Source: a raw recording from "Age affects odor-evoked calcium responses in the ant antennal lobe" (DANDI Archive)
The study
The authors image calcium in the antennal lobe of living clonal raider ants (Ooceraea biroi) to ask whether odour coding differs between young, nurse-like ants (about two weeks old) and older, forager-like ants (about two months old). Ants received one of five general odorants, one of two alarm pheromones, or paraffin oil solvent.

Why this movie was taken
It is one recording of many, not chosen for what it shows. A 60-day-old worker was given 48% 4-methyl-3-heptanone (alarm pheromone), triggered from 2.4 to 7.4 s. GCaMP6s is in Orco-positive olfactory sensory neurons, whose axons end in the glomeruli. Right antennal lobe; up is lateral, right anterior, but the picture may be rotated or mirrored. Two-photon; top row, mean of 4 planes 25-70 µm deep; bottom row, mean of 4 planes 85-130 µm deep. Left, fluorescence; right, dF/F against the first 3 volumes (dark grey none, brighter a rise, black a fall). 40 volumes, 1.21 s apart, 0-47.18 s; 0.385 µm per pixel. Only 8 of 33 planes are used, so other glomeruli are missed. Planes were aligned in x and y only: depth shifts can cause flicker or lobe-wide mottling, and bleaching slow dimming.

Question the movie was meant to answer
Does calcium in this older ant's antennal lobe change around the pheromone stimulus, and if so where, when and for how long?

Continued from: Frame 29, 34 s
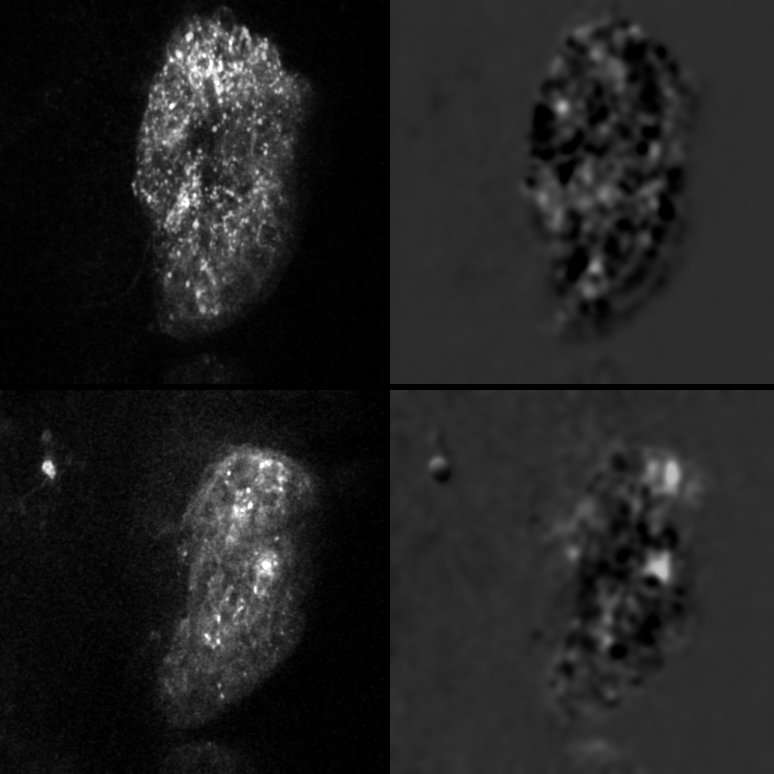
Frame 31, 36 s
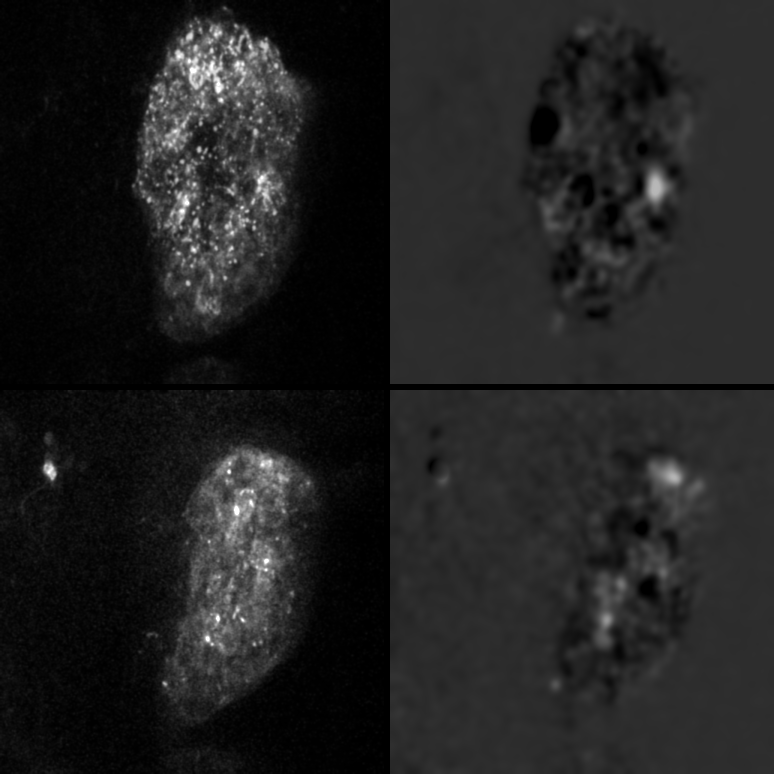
The flank glomerulus's sensory terminals still hold high calcium about 29 s after the trigger closed. The tissue stays displaced through 35 s, with the response visible in the deeper planes, and then returns by 36 s: the shallow site reappears as one compact spot, in raw fluorescence too, while its deeper counterpart almost vanishes. This reversal, with the lobe-wide mottling easing at the same moment, again fits a persistently active glomerulus moving in depth rather than a second burst of firing. The returning spot is smaller and weaker than on the plateau, which may be the first sign that calcium is clearing.

The deep corner glomerulus merges back from streaks into a single patch, its outer partner still faint. At a similar tissue position its rise was larger at 24 s, so a slow decline is likely there too.

The mid-deep streak strengthens on the return, so its fading before the last jump need not mean a waning response. A dark oval on the shallow opposite flank has deepened gradually since the first seconds and persists in both tissue positions, so a simple loss of puncta by displacement explains it poorly. Falling calcium in axons that were active at the start, or local bleaching, could both produce it; because the fall began before the odour, it is not evidence of pheromone inhibition.

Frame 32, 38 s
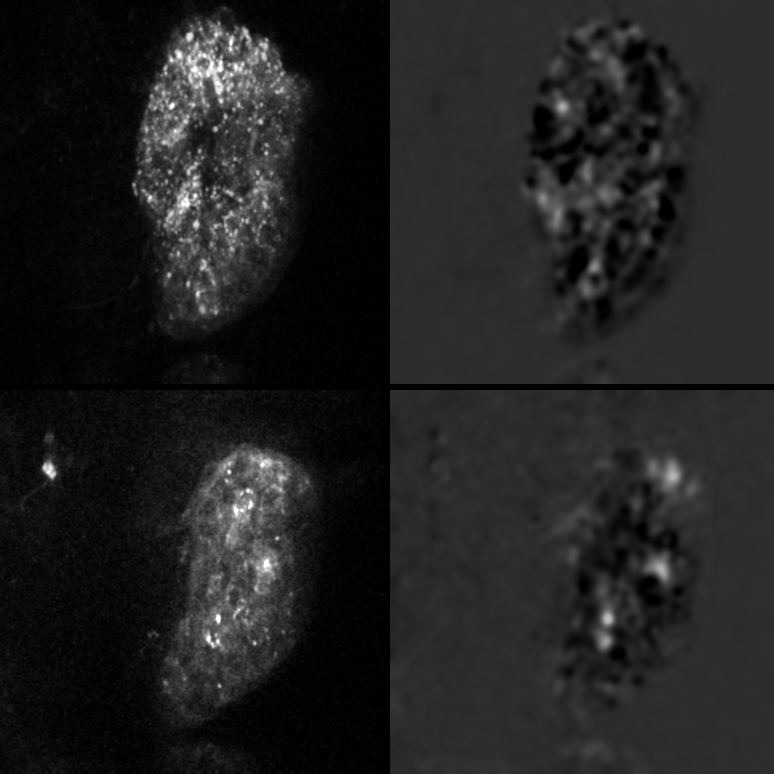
The flank glomerulus's sensory terminals still hold raised calcium about 30 s after the trigger closed, and the tissue has shifted in depth a fourth time. The shallow site disappears within one volume while its deeper counterpart brightens, in raw fluorescence too, and shallow mottling spreads across the lobe. That is too patchy and abrupt to be widespread excitation or inhibition. The deeper spot is now weaker than at 25 s, when the tissue lay in nearly the same displaced position, so calcium in these terminals is probably falling.

The deep corner glomerulus splits into streaks again. Its terminals remain active, but their rise is about a quarter to a third below that at 25 s, which supports a slow decline at this site too.

The mid-deep streak sharpens into two compact spots over bright raw puncta. Because it now strengthens with the displacement rather than the return, its brightness does not follow depth as simply as I implied; a weak third response and bright puncta moving into focus both remain possible.

The dark oval on the shallow opposite flank narrows but stays deep, so it is not confined to one tissue position. The cell-like body's paired edges nearly vanish, unlike at 28 s, so the brain probably does not return to exactly the same displaced position.

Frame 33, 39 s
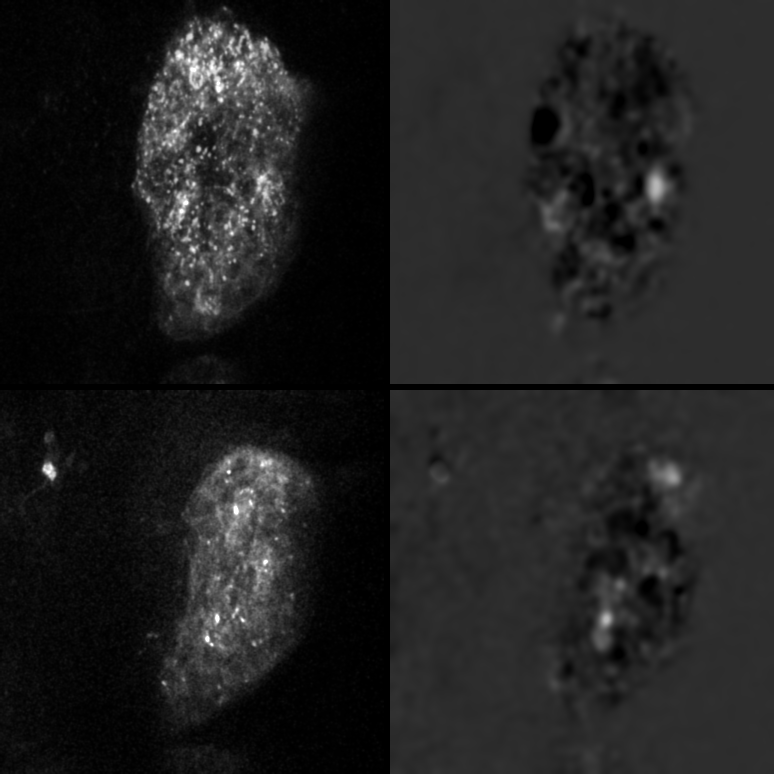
The flank glomerulus's sensory terminals still hold raised calcium about 31 s after the trigger closed, and the tissue has moved back in depth. The shallow site returns within one volume as a compact spot, with its puncta bright in raw fluorescence, while the deeper counterpart shrinks to a faint remnant and the shallow mottling eases. The rise is about a quarter smaller than during the 29-33 s plateau. Because the displaced volume just before was also weaker than its earlier counterpart, a slow decline now explains this better than incomplete realignment alone.

The deep corner glomerulus again merges from streaks into one softer patch, still clearly active but weaker than at 36 s.

The mid-deep pair survives the return, though its narrow-end member dims. Persistence in both positions slightly favours a weak third response, but the rise sits on a few bright puncta, so focus remains an alternative.

The dark oval on the shallow opposite flank looks larger again as the tissue returns, so depth shapes its outline, but its slow deepening since the start is not explained by these jumps.

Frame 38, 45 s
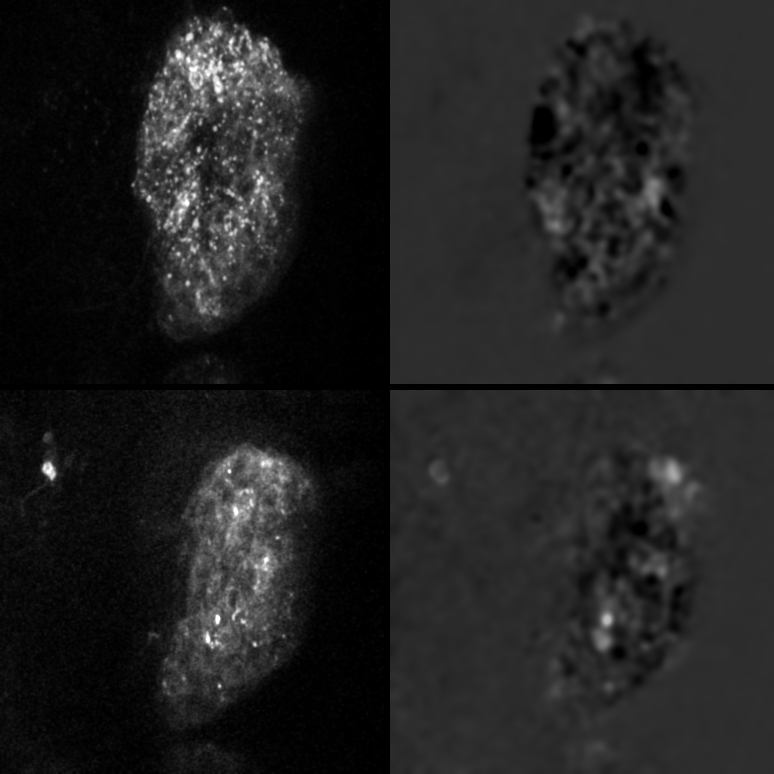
The flank glomerulus's sensory terminals still hold raised calcium about 37 s after the trigger closed, but at a lower level than before. The shallow site broadens at 40 and 44 s and narrows in the volumes between, as small depth shifts would do, yet even at its fullest it reaches only about 50% above baseline, against about 70% on the 29-33 s plateau. The lobe as a whole has dimmed much less, so bleaching alone does not explain the loss and the terminals are probably clearing calcium slowly. At 45 s the site dims sharply while only a faint, patchy rise appears beneath it. The tissue has probably shifted only part of the way this time, leaving the active terminals split between the two depth ranges or in unsampled planes between them.

The deep corner glomerulus stays active throughout at a similarly reduced level. At 45 s it is compact and brighter with its outer partner stronger again, probably through the same shift, so its response also outlasts the odour pulse by over half a minute.

The mid-deep pair blurs into a streak whenever the flank site is full and sharpens into spots over bright raw puncta when it narrows. This dependence on depth weakens the case for a third response. The opposite-flank clump of axonal puncta has almost sunk back into its surroundings, so its calcium rise was transient.

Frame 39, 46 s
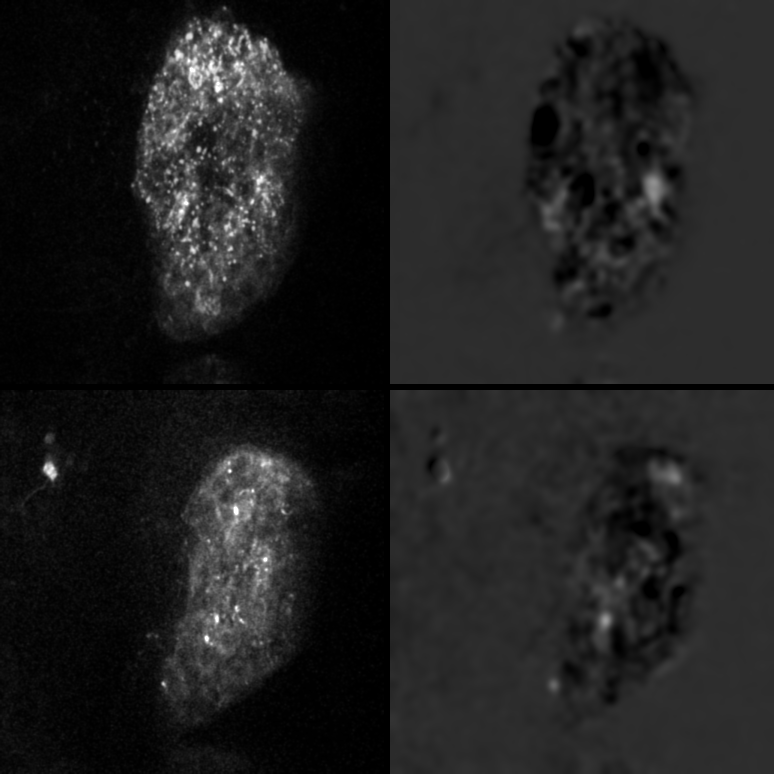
The flank glomerulus's sensory terminals still hold raised calcium about 39 s after the trigger closed. The shallow site brightens again into a compact spot, in raw fluorescence too, while the faint patchy rise beneath it thins to weak strands. That recovery within one volume supports a partial shift in depth as the cause of the sharp dimming at 45 s. The spot stays well below its plateau, in line with the slow decline seen since about 36 s.

The deep corner glomerulus softens into a single weak patch and its outer partner nearly disappears. The patch is also weaker than on earlier returns to this position, so calcium is probably clearing there while the response persists.

In the mid-deep pair, the narrow-end member fades with its raw puncta and the other dims, again pointing to focus more than a third response. A single punctum at the deep margin near the narrow end, seen on earlier returns too, brightens again; it is much smaller than the responding glomeruli and is probably an axon entering the planes. The cell-like body's paired edges return, confirming movement. The sustained response is still confined to two convincing sites.

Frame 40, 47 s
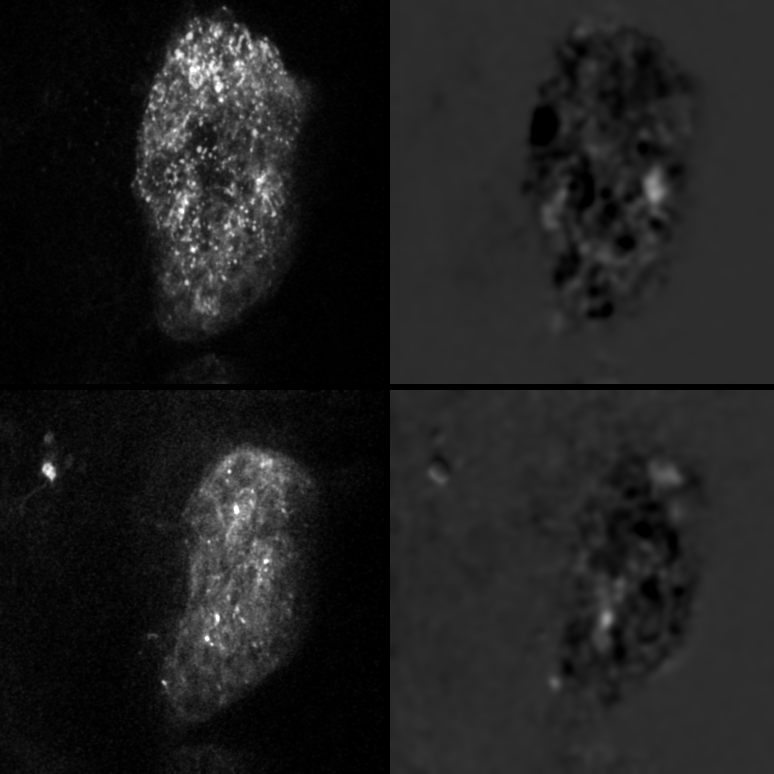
The flank glomerulus's sensory terminals still hold raised calcium as the recording ends, about 40 s after the trigger closed. The shallow spot is slightly fuller than a second ago and remains bright in raw fluorescence, while almost nothing is left beneath it, so the tissue has probably continued its return. Its rise is now only a little over half of what it was at 24 s in a similar position, so calcium has partly cleared.

The deep corner glomerulus dims and flattens but stays raised, at less than half its earlier level. The cell-like body's edges change orientation in the same volume, so movement may contribute, but the fall continues a trend seen in both tissue positions, and slow clearance of calcium is the likelier cause. The mid-deep spot persists over bright raw puncta and remains an unproven third response.

In this older ant, the pheromone therefore produced a sparse response, emerging within a few seconds of the trigger at two convincing sites, declining slowly and outlasting the recording. Lingering odour or slow receptor adaptation could sustain it. Its true end is unseen, unsampled glomeruli may also have responded, and one ant cannot reveal an age effect.

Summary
In the ant's antenna, odour binding to receptors paired with Orco depolarises sensory neurons, and spikes bring calcium into their terminals in the antennal lobe. GCaMP6s reports this input, not downstream activity. At 0-2 s no glomerulus-sized rise was convincing. By about 5-6 s, terminals were responding at two sites, a shallow flank glomerulus and a deep corner glomerulus; both were strong by 8 s and peaked at roughly 70-80% above baseline by 10-15 s. They stayed raised to 47 s without activity spreading to neighbours. From 22 s the flank signal repeatedly swapped between shallow and deep planes, most simply one active glomerulus shifting in depth. The shallow puncta at 0 s resemble those at 28 and 38 s, so the brain had probably occupied that position before the odour; the deep flank and corner sites are nevertheless far brighter at 28 s than at 0 s, supporting real activation. Compared at similar positions, the corner weakens slowly after about 25 s and the flank after about 33-36 s. By 47 s the flank keeps a little over half, and the corner less than half, of its earlier rise, more loss than the lobe's overall dimming explains. A small clump of axons on the opposite shallow flank brightened separately from 18 s, peaked at 21-24 s and had faded by about 45 s.

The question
Yes: presynaptic calcium rises after the pheromone trigger at two convincing, well-separated sites. The frames at 5-8 s show onset, those at 29-33 s a plateau on the flank while the tissue is nearly still, and 36-47 s a partial decline. The response lasts at least 40 s after the trigger closes, so its end is unseen. The movie answers where and when within the sampled planes fairly clearly; duration and rate of decline only partly, because depth shifts and bleaching alter brightness. A mid-deep third site is plausible but unproven, the late opposite-flank event may not be caused by the odour, and the falls do not establish inhibition. A dark oval beside that clump deepened from before the odour onward. Unsampled glomeruli, solvent controls, and the comparison with young ants remain open.

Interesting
1. Sensory terminals stay active long after a five-second pulse. Odour lingering at the antenna or slow receptor adaptation could explain this, and so could slow switching-off of the receptor: in Drosophila, some odorants hold one receptor active for minutes after a brief puff (PMC4735300). In another older ant given the same pheromone, a flank-like glomerulus rose and then faded almost to baseline by 47 s, so persistence varies. I am confident of the persistence, not the cause. Measuring odour with a photoionisation detector while recording antennal spikes, with longer imaging and solvent controls, would separate them.

2. The corner glomerulus may not be specific to alarm. In another recording of this ant, ethylpyrazine drove a glomerulus at the same place even more strongly and for as long, whereas a repeat of the pheromone gave a clear deep flank response and little at the corner, though the brain moved a lot. The ethylpyrazine signal forms a bright rim around a dark core, as the corner does here at 28 s, so its active terminals are probably concentrated in a rim. That these are the same glomerulus is likely, not certain. Full-stack imaging with depth correction and both odours given in turn would test this.

3. The late clump on the opposite flank sits at the end of a thin strand and switched on more than 10 s after the odour ended. In the ethylpyrazine recording a similar patch brightened at about the same place only from about 38 s, so it may be spontaneous activity rather than a delayed odour response. Confidence is moderate that calcium rose, low as to why. Long recordings without odour would tell.

4. A bright, cell-like body with a thin process lies outside the lobe. Olfactory sensory neuron somata sit in the antenna, and similar bodies with processes appear outside the lobe in two other older ants, so this is probably a central cell expressing GCaMP6s, though autofluorescence is not excluded. Its dF/F edges look like movement. Anti-GFP and nuclear staining, with non-transgenic controls, would tell.

